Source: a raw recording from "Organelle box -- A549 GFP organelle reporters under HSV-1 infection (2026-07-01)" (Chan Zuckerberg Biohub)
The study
Live A549 human lung adenocarcinoma cells, each well carrying one GFP-tagged organelle marker, are left uninfected or infected with mCherry-tagged herpes simplex virus 1 at MOI 3 and imaged every 3 h on a spinning-disk confocal.

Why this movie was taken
It is one field of the uninfected control (well A5; 9 fields with this marker), for comparison with 16 infected fields in well B5. The collection records organelle markers with and without infection; this field was not chosen for what it shows. Four panels show the same field. Top left: GFP-tagged G3BP1, a marker for stress granules, as a maximum projection that may not span the cells' whole depth. Top right: label-free phase, reconstructed from brightfield, one plane. Bottom left: the virus's mCherry channel, which reports infected cells, one plane. Bottom right: Hoechst (DNA), one plane. There are only 7 frames, at 0, 3, 6, 9, 12, 15 and 18 h after virus was added to the infected wells, so cells can move, divide or detach unseen between frames. Scale 0.351 µm per pixel. Contrast is fixed, with gamma 0.7 for fluorescence; the brightest parts can saturate. Bleaching, drift and focus are not corrected. Fields of one well may overlap and are not independent replicates.

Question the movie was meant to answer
Without infection, do the G3BP1 signal, cell shape, cell number and nuclei change over 18 h, and if so how?

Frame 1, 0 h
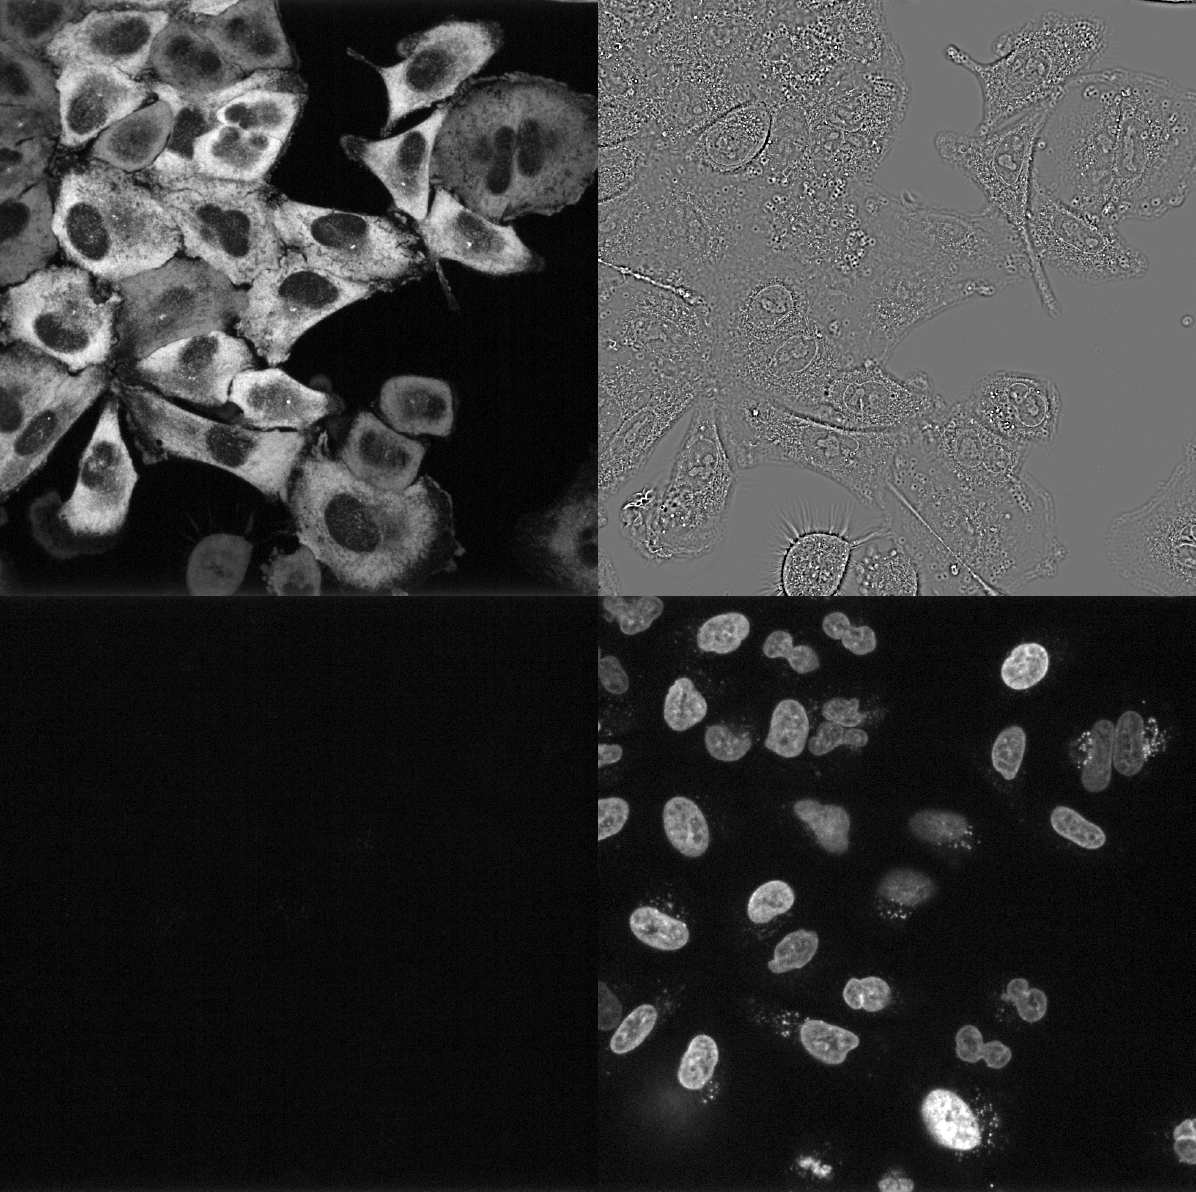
These A549 lung carcinoma cells form a loose epithelial island with free edges, and each carries GFP-tagged G3BP1, an RNA-binding protein. Other work shows that G3BP1 is normally dispersed in the cytosol. When stress or viral double-stranded RNA stalls translation initiation, released mRNA drives G3BP1 to condense into stress granules. The infected wells test whether HSV-1 provokes or blocks that switch; this uninfected field shows what growth and imaging do on their own.

The cells start essentially unstressed: G3BP1 fills the cytoplasm diffusely and is largely excluded from nuclei, with none of the multiple large granules of a stress response. Several cells hold one or two tiny bright foci, often near the nucleus; these could be small condensates, tag aggregates or centrosome-associated protein. G3BP1 level varies widely between cells, probably from unequal expression and cell thickness.

The population is proliferating. One rounded cell at the lower edge, anchored by retraction fibres, has condensed chromatin and no nuclear exclusion of G3BP1, as expected in mitosis after envelope breakdown. Its blebbing neighbour already excludes G3BP1 from a small, bright nucleus, so it may have just left mitosis, though it could be dying. Lobed nuclei fit an aneuploid tumour line. A spread shape with two nuclei looks binucleate, but a fine phase boundary runs between them, so it is probably two tightly abutting cells. An out-of-focus Hoechst glow beside a lower-left cell may be a loose, rounded cell above the plane. Hoechst specks beside nuclei are probably dye in lysosomes. The mCherry channel is empty, as expected without virus.

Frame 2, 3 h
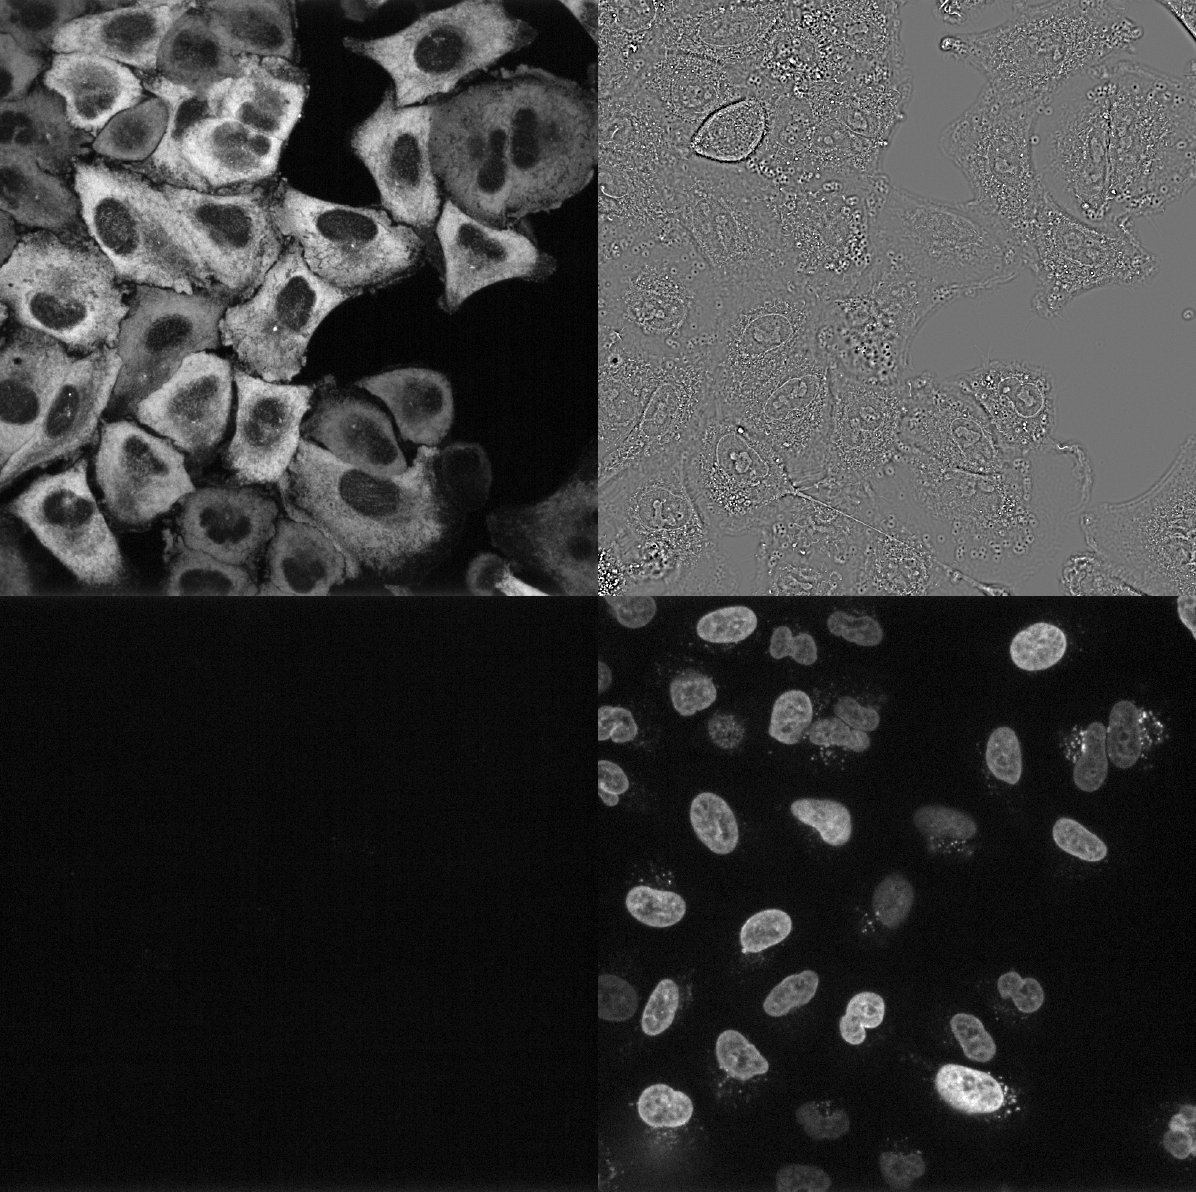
The island keeps proliferating and closing its gaps, with no sign of stress. Where two rounded cells sat at the lower edge, three flat ones now adhere, with similarly low G3BP1, lobed nuclei and G3BP1 excluded from them again. Probably the mitotic cell divided, its envelopes reformed and its daughters respread, while its blebbing neighbour survived as the third, which fits a cell fresh from division better than a dying one. A cell could instead have crawled in from outside the field.

Another cell inside the island, already compact at 0 h, now has a sharper outline. Its nucleus has shrunk by about a quarter in area and become dim and speckled, and its nucleoli are no longer visible in phase, yet it still excludes G3BP1, so the envelope is probably intact. This may be the approach to mitosis or prophase; shrinkage towards death is not excluded.

Elsewhere, cells remodel adhesions: stretched cells shorten, the thin trailing process near the free edge is gone, and edge cells spread broader lamellae, narrowing the lower gaps. This suggests tail retraction and actin-driven spreading.

G3BP1 remains diffuse, with only one or two foci in some cells, so neither growth nor imaging has triggered stress-granule assembly. mCherry remains absent.

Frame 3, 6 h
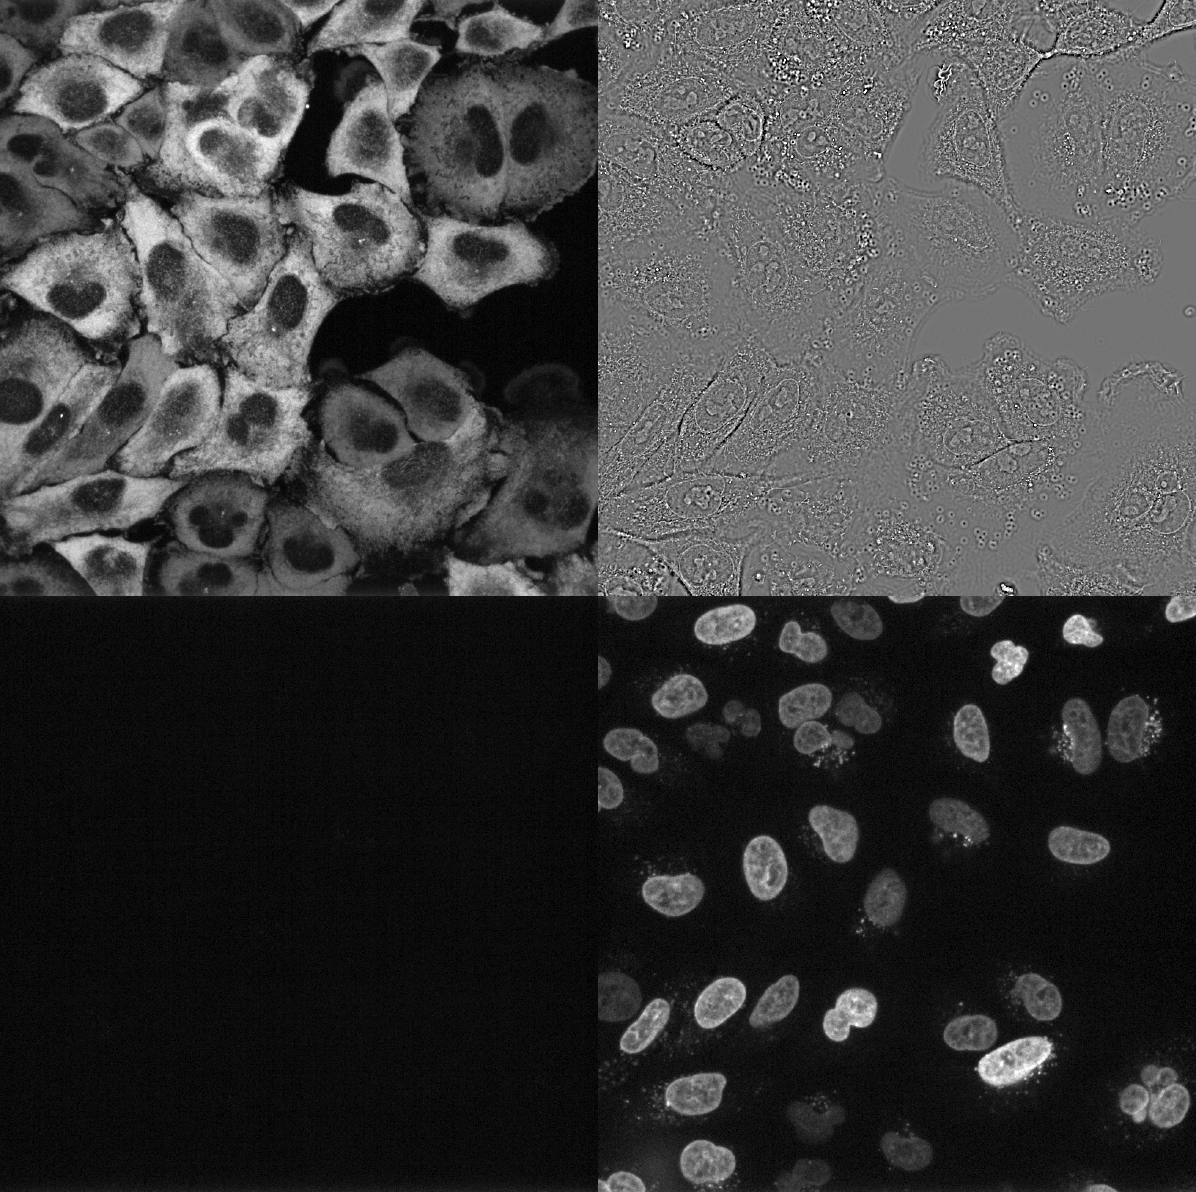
The uninfected island keeps dividing and spreading. The compact cell suspected of entering mitosis has been replaced by two small, adjoining cells with dim, lobed nuclei and G3BP1 excluded from them, so it almost certainly divided rather than died. At the upper free edge, a cell with one large, bright nucleus has given way to two with smaller, bright, lobed nuclei. This is probably another division, though arrivals from outside the field are possible.

Migration and spreading narrow the gaps: an upper free-edge cell now meets its neighbour across the opening, and a cell with a multilobed nucleus has advanced from the lower corner behind a thin, ruffled margin, suggesting actin-driven protrusion. The cell-free area has fallen from about a third of the field at 0 h to about an eighth. In the spread pair, the nuclei have drawn apart and the boundary seen in phase since 0 h now also shows as a seam in G3BP1, favouring two abutting cells over one binucleate cell.

G3BP1 remains diffuse. Single perinuclear foci are seen again in the same cells, which favours stable centrosomal protein or aggregates over transient stress granules. mCherry stays absent.

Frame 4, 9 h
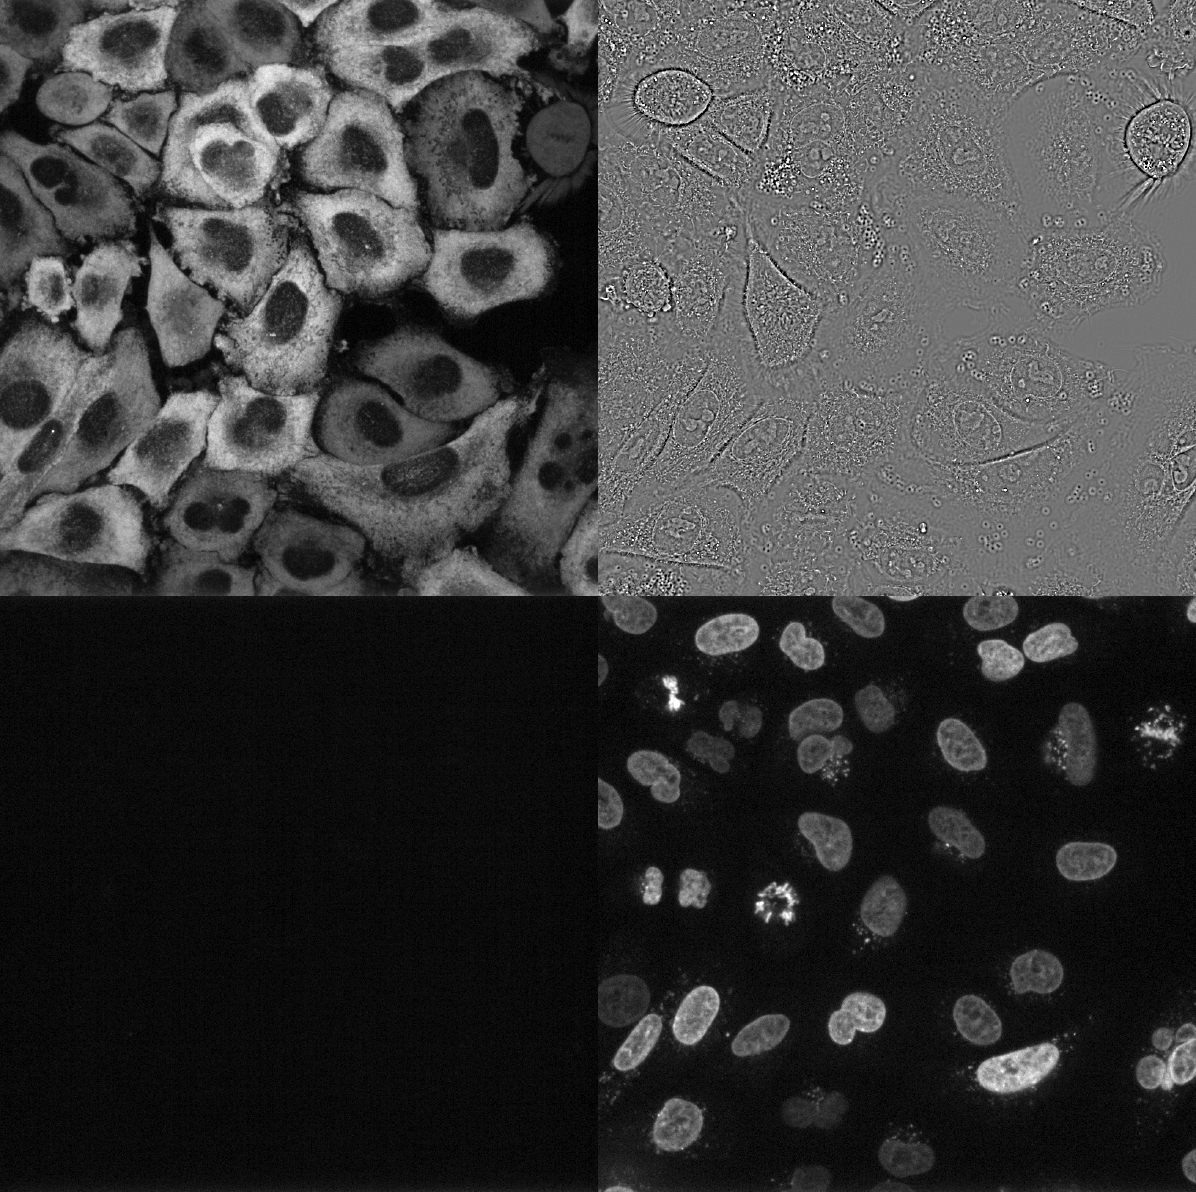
The island has reached a burst of division, with several cells caught at different mitotic stages. Beside the left-hand cluster, a cell has rounded up with its chromatin condensed into a compact, plate-like mass, probably metaphase. The right-hand partner of the abutting, spread pair has rounded up alone on retraction fibres, confirming two separate cells; its scattered chromatin suggests prometaphase. A third, still angular cell has chromosomes in a ring, typical of prometaphase seen along the spindle axis. Nearby, a cell with a kidney-shaped nucleus has become two small cells with compact nuclei, probably just past cytokinesis.

G3BP1 spreads through all three mitotic cells without granules, as expected once the nuclear envelope opens, while the new daughters already exclude it from their nuclei. The diffuse signal in the mitotic cells is about a quarter to almost a half lower than around the same cells' nuclei at 6 h. Mixing with the nuclear volume probably contributes, as may mitotic swelling known from other cells (PMC7423972) and the change of shape under a limited projection; loss of protein cannot be judged here. Interphase foci persist, one in the hollow between nuclear lobes, which fits a centrosome.

Neighbours have spread to close the upper gap. mCherry stays absent.

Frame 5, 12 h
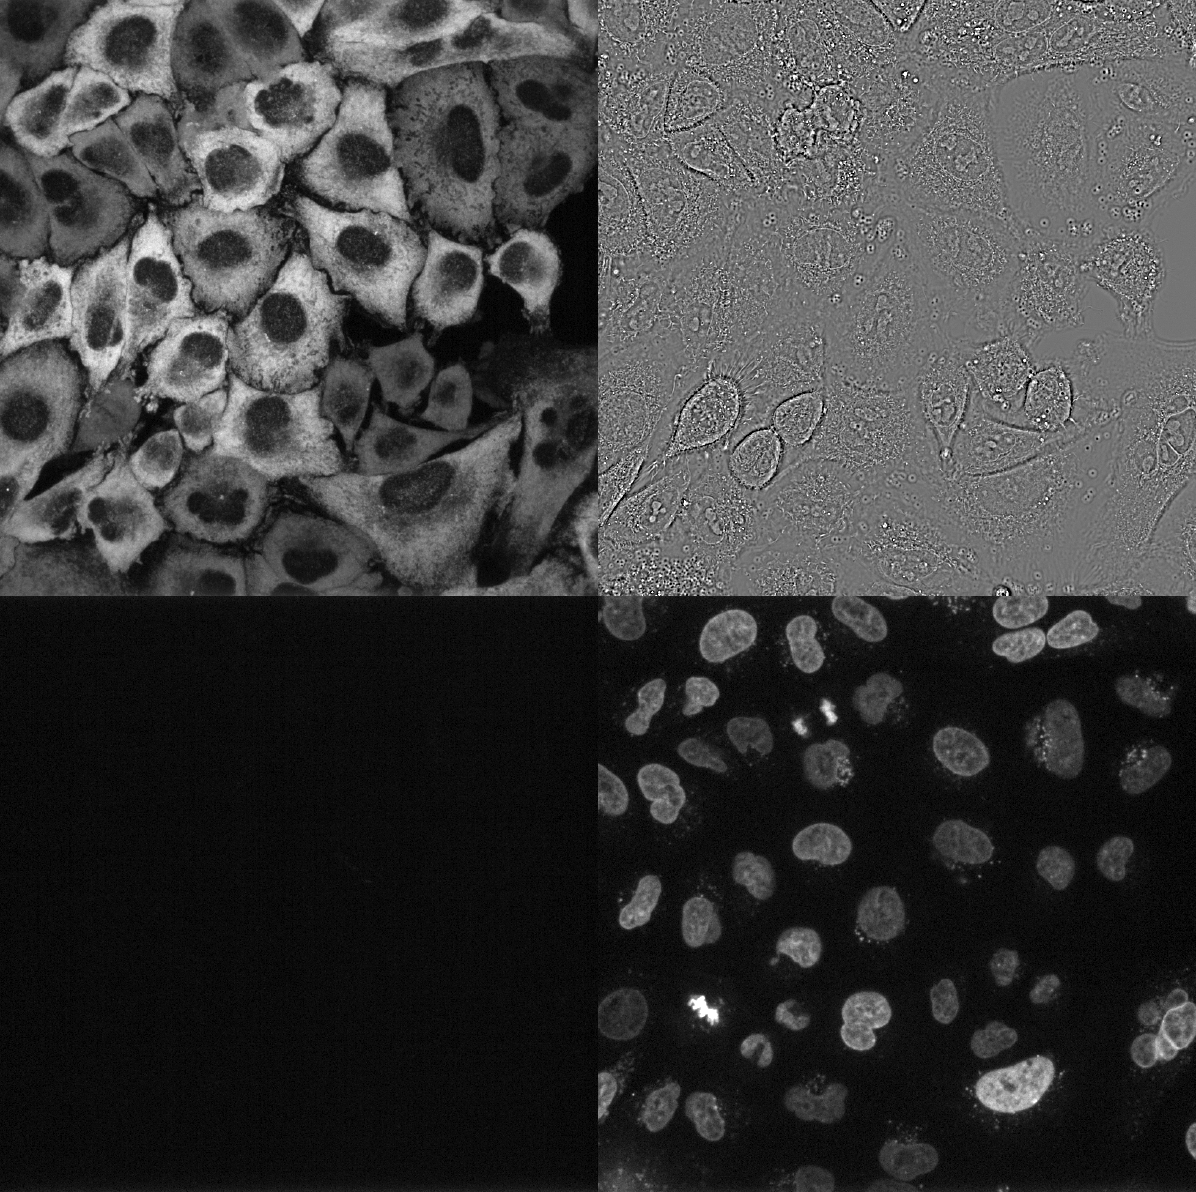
The division wave peaks or continues: all three cells in mitosis at 9 h now appear as pairs of small, flatter daughters, so they satisfied the spindle checkpoint and finished within 3 h rather than arresting. Other cells divided unseen between frames. The two low-G3BP1 neighbours beside the large, spread cell have become four, and single cells near the right-hand gap and lower left have become pairs. One lower-left pair is still rounded, so it probably divided recently.

Two further cells are mid-mitosis. One has a compact chromosome plate, probably metaphase, which appears as a faint dark band in its otherwise diffuse G3BP1. The other has two separated chromatin masses in a blebbing, pinched body, fitting late anaphase or telophase with actomyosin contraction.

New daughters already exclude G3BP1 from their nuclei, and no cell shows multiple large granules. The focus between the nuclear lobes persists. Crowding rises without obvious death, and mCherry stays absent.

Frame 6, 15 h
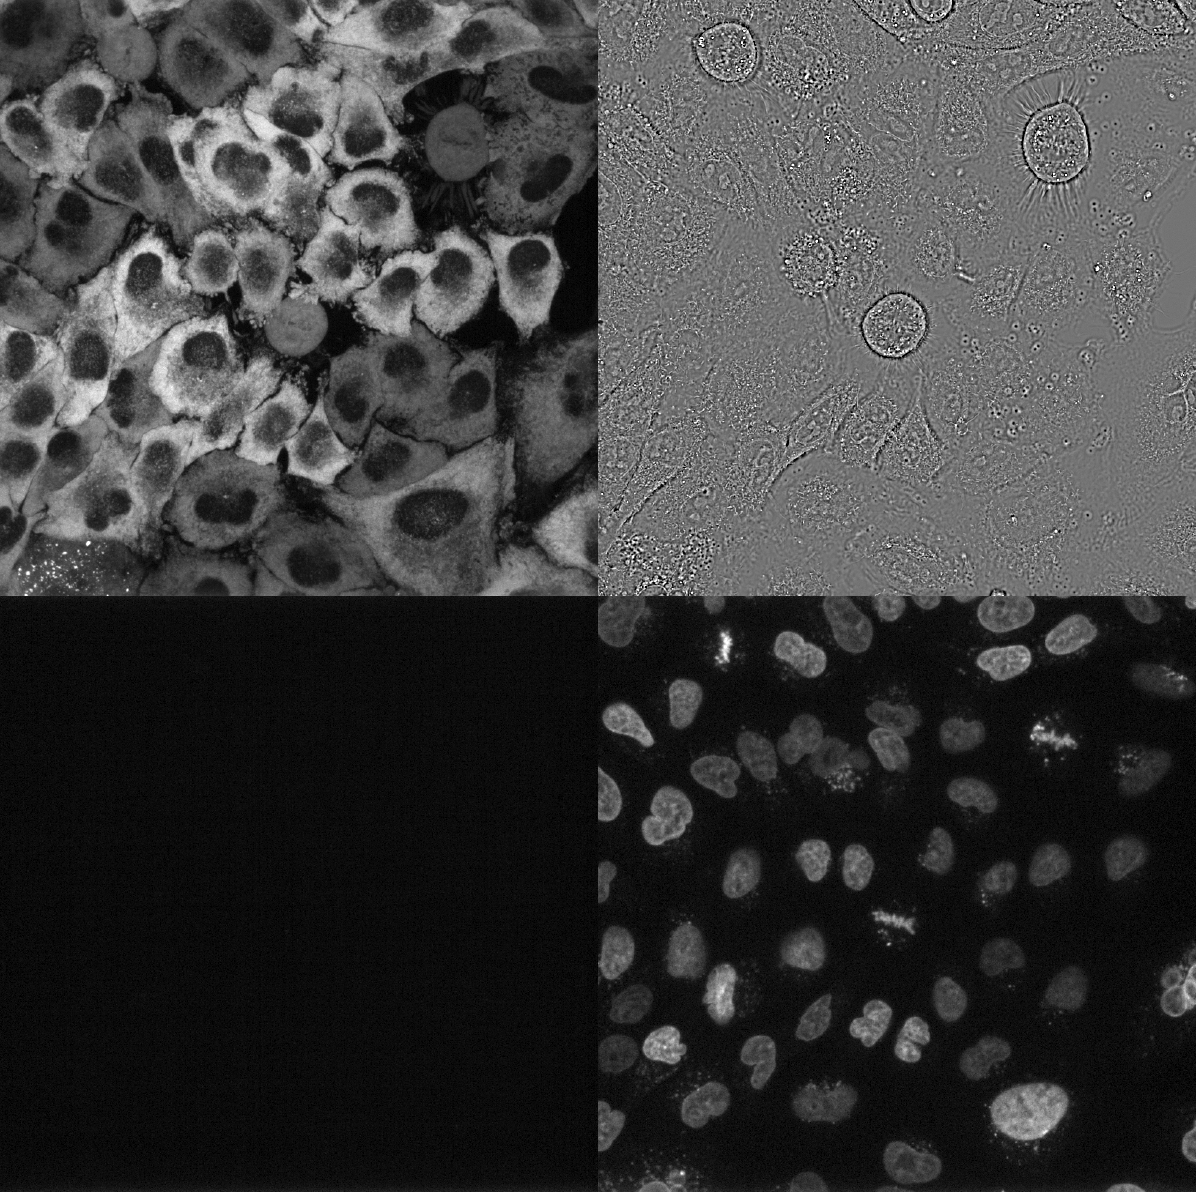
One cell at the lower-left corner has broken the diffuse G3BP1 pattern: about 60 bright puncta, mostly 0.8 to 2 µm across, now fill visible cytoplasm that was smooth at 12 h. The cell probably assembled stress granules in response to a private stress, since its neighbours stay diffuse and mCherry is absent. It was already coarsely granular in phase at 9 and 12 h, so damage or vacuolation may have come first. The puncta do not coincide with its Hoechst specks in the one plane shown, so dye-filled lysosomes are a weaker explanation, though G3BP1 aggregates and other autofluorescence remain possible.

Proliferation continues elsewhere. Three cells have rounded with chromosomes in edge-on plates, typical of metaphase, each plate a dark slit in G3BP1 that otherwise fills the cell. One is the large, spread cell near the upper gap, now held by radial retraction fibres. In it and in the central plate cell, diffuse G3BP1 signal is about a third lower than at 12 h, repeating the mitotic dip. The earlier plate and telophase figures are gone, so those cells have probably exited mitosis. New small pairs, including one at the centre and one beside the low-G3BP1 group, point to further unseen divisions. That group has respread, and the focus between the nuclear lobes persists.

